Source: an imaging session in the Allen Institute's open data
# One picture, shifting sets of cells: a column of visual cortex in a mouse learning to spot changes

A picture flashes five times, and a set of neurons in primary visual cortex (V1) answers each flash. The mouse twitches. From the sixth flash of the same picture most of those neurons lose over half their response, and others take over. Such partial handovers happened dozens of times in this session, while the animal's job was to report when the picture really changed.

The cortex had a separate signature for real changes: one oversized response, whose relative size grew from the deepest cells to the surface. Neurons near the surface responded about three times as much to a new picture as to a repeated one, and the deepest only 1.4 times as much. The mouse used only part of what her cortex offered. She mostly missed the two pictures that drove this column least.

## The circuit and the experiment

Visual input from the thalamus enters V1 mainly in layer 4 and passes up to layer 2/3. Above lies layer 1, where a few inhibitory neurons sit among dendrites and axons arriving from distant areas. Here a 400 µm square of V1 was imaged for an hour at eight depths from 41 to 326 µm, 9.5 times a second. I take the top plane as layer 1 and the bottom one as near layer 4, judging mainly from depth.

The mouse, a 15-week-old female, expressed the calcium indicator jGCaMP8s in neurons generally (Snap25-Cre), concentrated in cell bodies. Excitatory and inhibitory cells are therefore mixed and unlabelled. The results rest on about 2,400 cells, 28 of them in layer 1, after removal of likely duplicates and cells at the field's edge. Activity is given as fractional fluorescence change, ΔF/F. A flash response is the rise above the preceding grey screen.

The mouse was head-fixed on a wheel, at the training stage that introduces natural photographs. One of eight images flashed for 0.25 s every 0.75 s. The image changed 306 times, and a lick within about 0.75 s earned water. Eighteen changes brought free water and are left out of the lick counts. The mouse worked for some 34 minutes and then nearly stopped.

The basic visual responses were strong. At 207 µm they reached half height about 65 ms after flash onset, in every third of the session. Flashes excited 91% of cells (77% after stronger subtraction of the surrounding tissue's fluorescence) and suppressed 3%, and 98% distinguished among the images. A cell's best image evoked more than 10% ΔF/F in 31% of cells at 84 µm and in 83% at 288 µm, a known trend with depth (O'Herron et al., 2020). A single flash of a new image identified it correctly in 99% of held-out trials.

## 1. The same image can drive different sets of cells

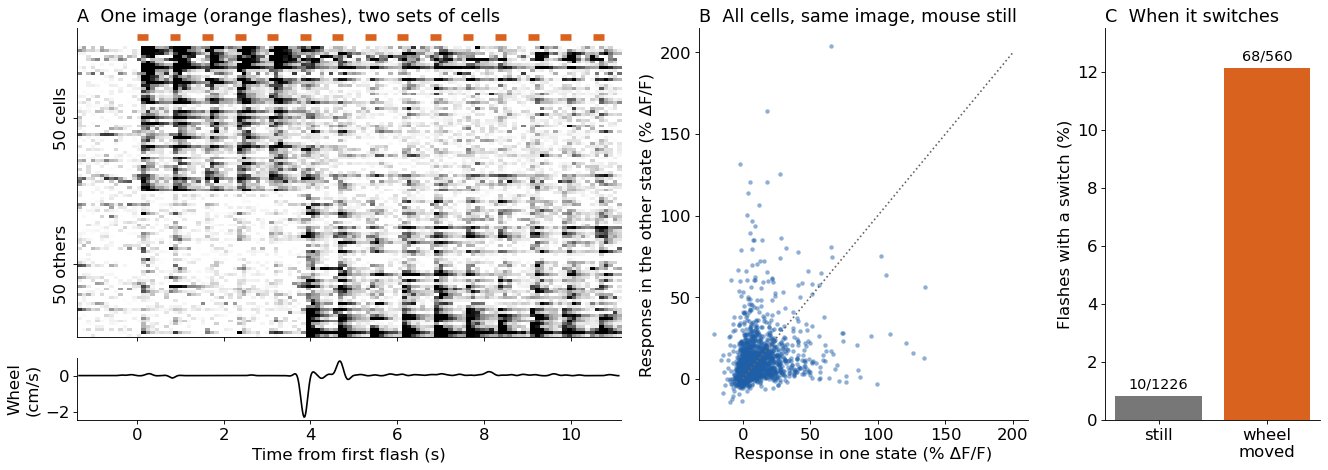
Panel A shows one of the clearest handovers, with darker shades for more activity and with cells chosen from other showings of that image. Seven of the eight images behaved this way, three of them beneath a larger overall rise and fall of the response. The numbers below come from the four clearest.

The response to each of the four moved along a range, often in jumps. Its two ends can be treated as two states (panel B). Among cells responding above 20% ΔF/F in either state, 57% responded at least three times more in one than in the other, against about 2% by chance. This held with the mouse still, and with the state judged only from cells in other planes. The whole column moved together: two separate sets of four planes agreed on the state with correlations of 0.84 to 0.97.

There were 78 large jumps between successive flashes of an unchanged image. They occurred on 12% of flashes when the wheel had just moved and on 0.8% when it had not (panel C). The handover was partial. Response patterns on either side of a jump correlated at 0.21, against 0.55 without a jump and 0.02 across a real change.

The new state lingered, with a correlation of 0.4 to 0.5 six seconds later. It even outlasted the picture. The state just before an image change predicted the state of the next image's response (rank correlation 0.72 over 64 changes, at most 0.40 in shuffles).

A shift of focus, or a change in each cell's excitability, should affect a cell's responses to all images alike. That did not happen. Cells responding unusually well to one image had no advantage for the next (correlation 0.03, against about 0.3 over a similar interval within one image).

The probable cause is eye position. Head-fixed mice make saccades of about 12 degrees when they try to turn the head (Meyer et al., 2020). A saccade would put a different part of the photograph on the column's receptive fields and leave it there. No eye record was available, so this is an inference.

Freshly recruited cells ought then to treat the picture as new, and they did so only in part. Their first response after a lasting jump was 1.2 to 1.4 times their next three, compared with 1.65 times after a real change. The column as a whole gave 8.2% ΔF/F at a jump and 7.4% on the flash before, but 13% at real changes to these images. Perhaps adaptation is pooled over a wide part of the scene, or perhaps a signal accompanying the movement damps the response. Both are guesses. The jumps did not seem to fool the mouse, who licked after 4 of the 21 that could be tested, about her rate for other repeats.

## 2. Preference for a new image grows toward the surface

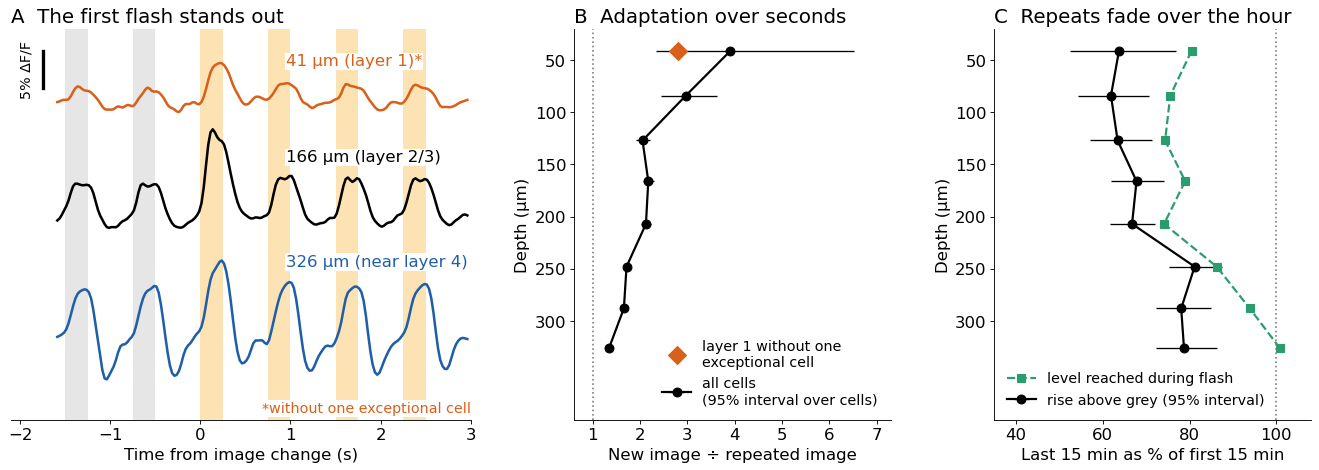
Two thirds of cells (66%) responded significantly more to the first flash of an image than to its sixth through tenth flashes. Only 1.5% did the reverse. In the still mouse the drop was essentially complete by the second flash. The mean response fell from 9.7% to 5.3% ΔF/F and stayed near that level.

The size of the drop depended strongly on depth (panels A and B). The first flash evoked about 1.4 times the repeated response at 326 µm, 1.7 times at 248 to 288 µm, just over twice at 127 to 207 µm and 2.9 times at 84 µm.

Layer 1 reached about 4, but one exceptional cell supplied a third of its response to changes. That cell gave about 70% ΔF/F to a new image and 4% to repeats. The other 27 together had a ratio of 2.8, like the top of layer 2/3. Nor were layer 1 cells pure change detectors: 20 of the 28 distinguished among the images, and the exceptional cell responded strongly to only four.

These ratios come from some 160 changes without licking or wheel movement, most of them after the mouse stopped working, so action and reward do not explain them. Nor do the small responses of shallow cells: among cells matched for response strength, the ratio still ran from 1.2 to 2.7. Stronger background subtraction made the gradient slightly steeper. It was already present in the first 155 ms, running from 1.3 to 3.0.

Depressing synapses can supply the short memory this task needs, as modelling of the same task has shown (Hu et al., 2021). The gradient probably arises because each relay inherits the adaptation of its inputs and adds its own, though firing thresholds and the indicator's nonlinearity could magnify it. Its early appearance favours that account over slow feedback. The recording cannot separate adaptation from an active signal of surprise, since every change was both.

## 3. The upper layers also fade most over the hour

The slow decline split the column in two (panel C above). In the last 15 minutes, responses to repeats in the still mouse were 62 to 69% of their initial size from layer 1 down to 207 µm, and 76 to 82% below that. In the two deepest planes even this loss came mostly from rising activity between flashes. The level those cells reached during a flash hardly changed, while in the upper five planes it fell by a fifth to a quarter.

Responses to new images faded in the same order. In their first 155 ms, before the mouse moved or licked, they kept 68 to 83% of their size in the upper five planes and over 90% below.

The fading began before the mouse gave up. By minutes 19 to 34, layer 1 responses to repeats had lost a quarter, and the three deepest planes had lost almost nothing. Optical decay is an unlikely sole cause. Raw brightness fell by 10% or less, with no orderly depth trend, and focus drifted less than 3 µm in the seven planes where it could be measured.

The pattern across cells changed gradually too. Two showings of one image correlated at 0.65 when under two minutes apart and at 0.52 when over 40 minutes apart. Different images correlated at 0.09. The states of the first finding also shifted over the hour, so some of this apparent drift may be gaze.

Upper-layer cells may be habituating to the photographs. Familiar images are known to evoke less activity than novel ones in this task (Garrett et al., 2020). Falling thirst and arousal could produce the same decline, and one session cannot separate the two.

## 4. The mouse missed the images that drove the column weakly

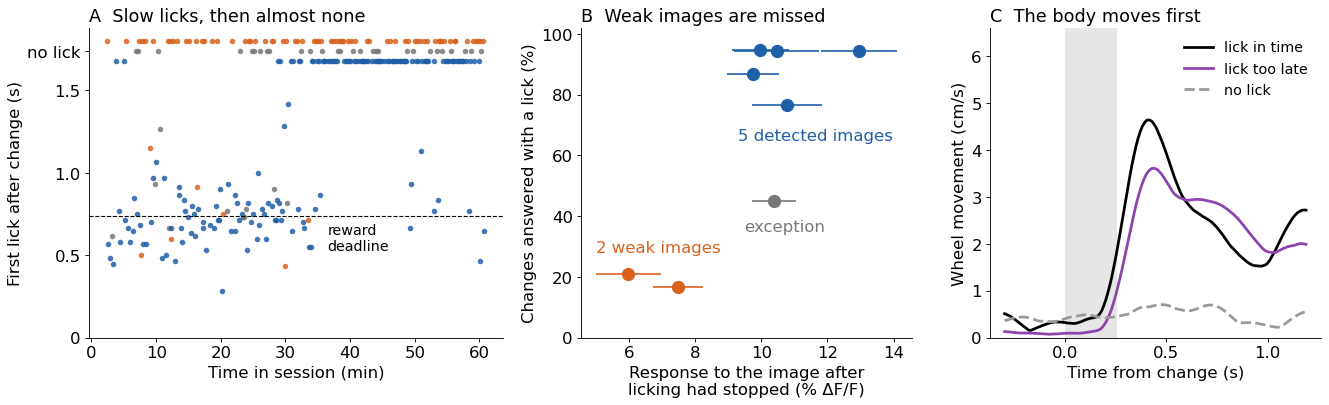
While working, the mouse licked within 1.5 s of 94 of 144 changes (65%), compared with about 20% of repeated flashes. She was slow. The median lick came at 0.72 s, and 41 of the 94 came too late for water (panel A). Her body reacted much sooner: the wheel began to turn at a median of 0.25 s, before late licks as well as timely ones (panel C). Many scored misses were therefore detections with a slow tongue. After minute 34 she answered only 10 of 140 changes.

The true misses depended on the incoming picture. Five images drew licks on 78 of 87 changes, one on 9 of 20, and the remaining two on just 7 of 37, no better than guessing. Changes away from those two were easy, drawing licks on 33 of 37.

Those two images were also the column's weakest stimuli (panel B). They evoked 6.7% ΔF/F against 10.8% for the five easy ones. These responses were measured later, when the mouse sat still and ignored the changes, so licking cannot have produced the difference. The pair was weakest on repeats too, and may simply be harder to see. Across images, response and lick rate correlated at 0.79 (p about 0.02). With only eight images this is fragile: it rests on the weak pair, and the image answered 9 times in 20 drove the column well.

Pooled over images, responses were much larger before a lick than before a miss, 14.0% against 9.1%. That looks like a decision signal, but it was mostly the picture. For a given image, the gap shrank to 1.7 ± 0.8 percentage points. It was only 0.7 ± 0.7 points in the first 155 ms and grew to 4.1 ± 0.9 points by 0.4 to 0.5 s, when the body was already moving.

The information the mouse needed was there. A weighted sum of the cells, tested on held-out trials, flagged 35 of the 37 changes to the weak images, with two false alarms on the preceding repeats. My guess is that this learner responded to a surge in total activity and had not learned to use the pattern. Similar one-way difficulty occurs in trained mice and is partly reproduced by models built on adaptation (Hu et al., 2021).

## 5. Running lifts layer 1 and splits the cells below

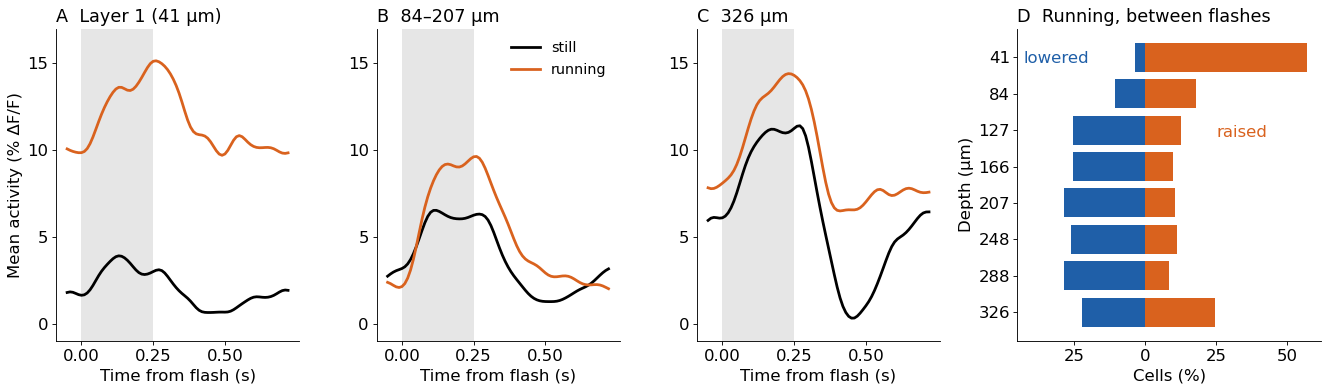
The mouse ran for only 4% of the session, mostly late. Eleven bouts, at a median 14 cm/s, could be compared with still periods showing the same images within five minutes.

Mean activity on the grey screen just before each flash was nearly equal in the two conditions, at 3 to 4% ΔF/F. That equality hid large opposing effects. Running raised 13% of cells, by a median 12 points, and lowered 25%, by a median 7 points. Almost no cells passed the same test with running times shifted. Each cell's effect was consistent between earlier and later bouts (correlation 0.79).

Layer 1 stood apart (panels A and D). Sixteen of its 28 cells were raised and one was lowered. Their mean went from 1.6% to 10.1%, and the median cell gained about 5 points. At 127 to 288 µm the balance reversed, with 27% lowered and 10% raised. The deepest plane split about evenly. Because the screen was uniformly grey, gaze is an unlikely explanation, and stronger background subtraction gave similar overall fractions. A small shift of focus during running could contribute to the decreases.

Running also enlarged flash responses, but mainly in the upper column. At 84 to 207 µm they grew 1.7-fold, with an increase in all eleven bouts (panel B). At 288 to 326 µm they did not change.

Locomotion is known to enlarge visual responses and to recruit several classes of inhibitory neuron (Pakan et al., 2016), with marked differences among subtypes (Bugeon et al., 2022). The layer 1 cells here were probably driven by arousal-related input such as acetylcholine. Added inhibition could then explain the quieter background below. Running and arousal were not separable in this recording.

## 6. The deepest cells dip after each flash and then recover

In the still mouse, cells at 326 µm did not simply decay to rest after a flash (shape shown in panel C above). Their mean fell from a peak of 12.7% ΔF/F to 0.4% about 0.22 s after the image vanished. It then climbed back to 6% while the screen was still grey.

This recovery was significant in 80% of cells at that depth and followed all eight images. It averaged 5.6 points there, 3.3 at 288 µm and only 0.8 to 1.8 in the shallower planes. Most of it survived stronger background subtraction. Running cut it to less than a fifth, largely by filling in the dip.

A rise before a predictable flash might be anticipation. Two observations argue against that. The rise was no smaller after the mouse stopped working (6.0 points, against 5.1 before). And during the single 20-second grey screen after the final flash, these cells settled near 7%, about the level they were climbing toward. They seem to have substantial resting activity that each flash briefly interrupts. A likely mechanism is a wave of inhibition, or a pause in thalamic input, that is strongest in quiet wakefulness. No flashes were omitted, so the decisive test of anticipation is missing.

## 7. Neighbours are only slightly more alike than distant cells

From 127 µm downward, a cell's image preferences were highly repeatable, correlating at 0.94 between halves of the data. They said little about its neighbours. Cells in adjacent planes and within 60 µm sideways had preferences correlated at 0.086, against 0.058 for cells over 200 µm apart. The difference exceeded all shuffles of position and survived stronger background subtraction, though both values then roughly halved.

Shared flash-to-flash fluctuations were also weak. They fell from 0.044 for cells 15 to 30 µm apart in one plane to 0.024 beyond 300 µm. Cells stacked more than 100 µm apart in depth shared 0.027. Tuning mattered about as much as position: pairs in different planes shared 0.045 if they liked the same images and 0.016 if their preferences were opposed.

This is the intermingled arrangement known from mouse V1, with a faint local bias that probably reflects overlapping receptive fields. The first finding adds a caution. Similarly tuned cells would rise and fall together whenever the eye moved, so their shared fluctuations need not mean that they are connected.

## What this column suggests

In this one mouse, the deepest cells carried a comparatively steady account of the picture. Toward the surface, responses depended more on whether the picture was new, how long the session had run and whether the animal was running. Layer 1, sampled by only 28 cells, stood clearly apart only during running. In adaptation and fading it resembled the top of layer 2/3.

The identity of the active cells was an imperfect guide to change, because it could partly turn over with a twitch. The size of the first response was more resistant to such twitches, but it was small for weak pictures. A learner relying on size would tend to miss the same two pictures as this mouse did. Whether she actually relied on it would take eye tracking, later sessions and a direct manipulation of these cells to establish.

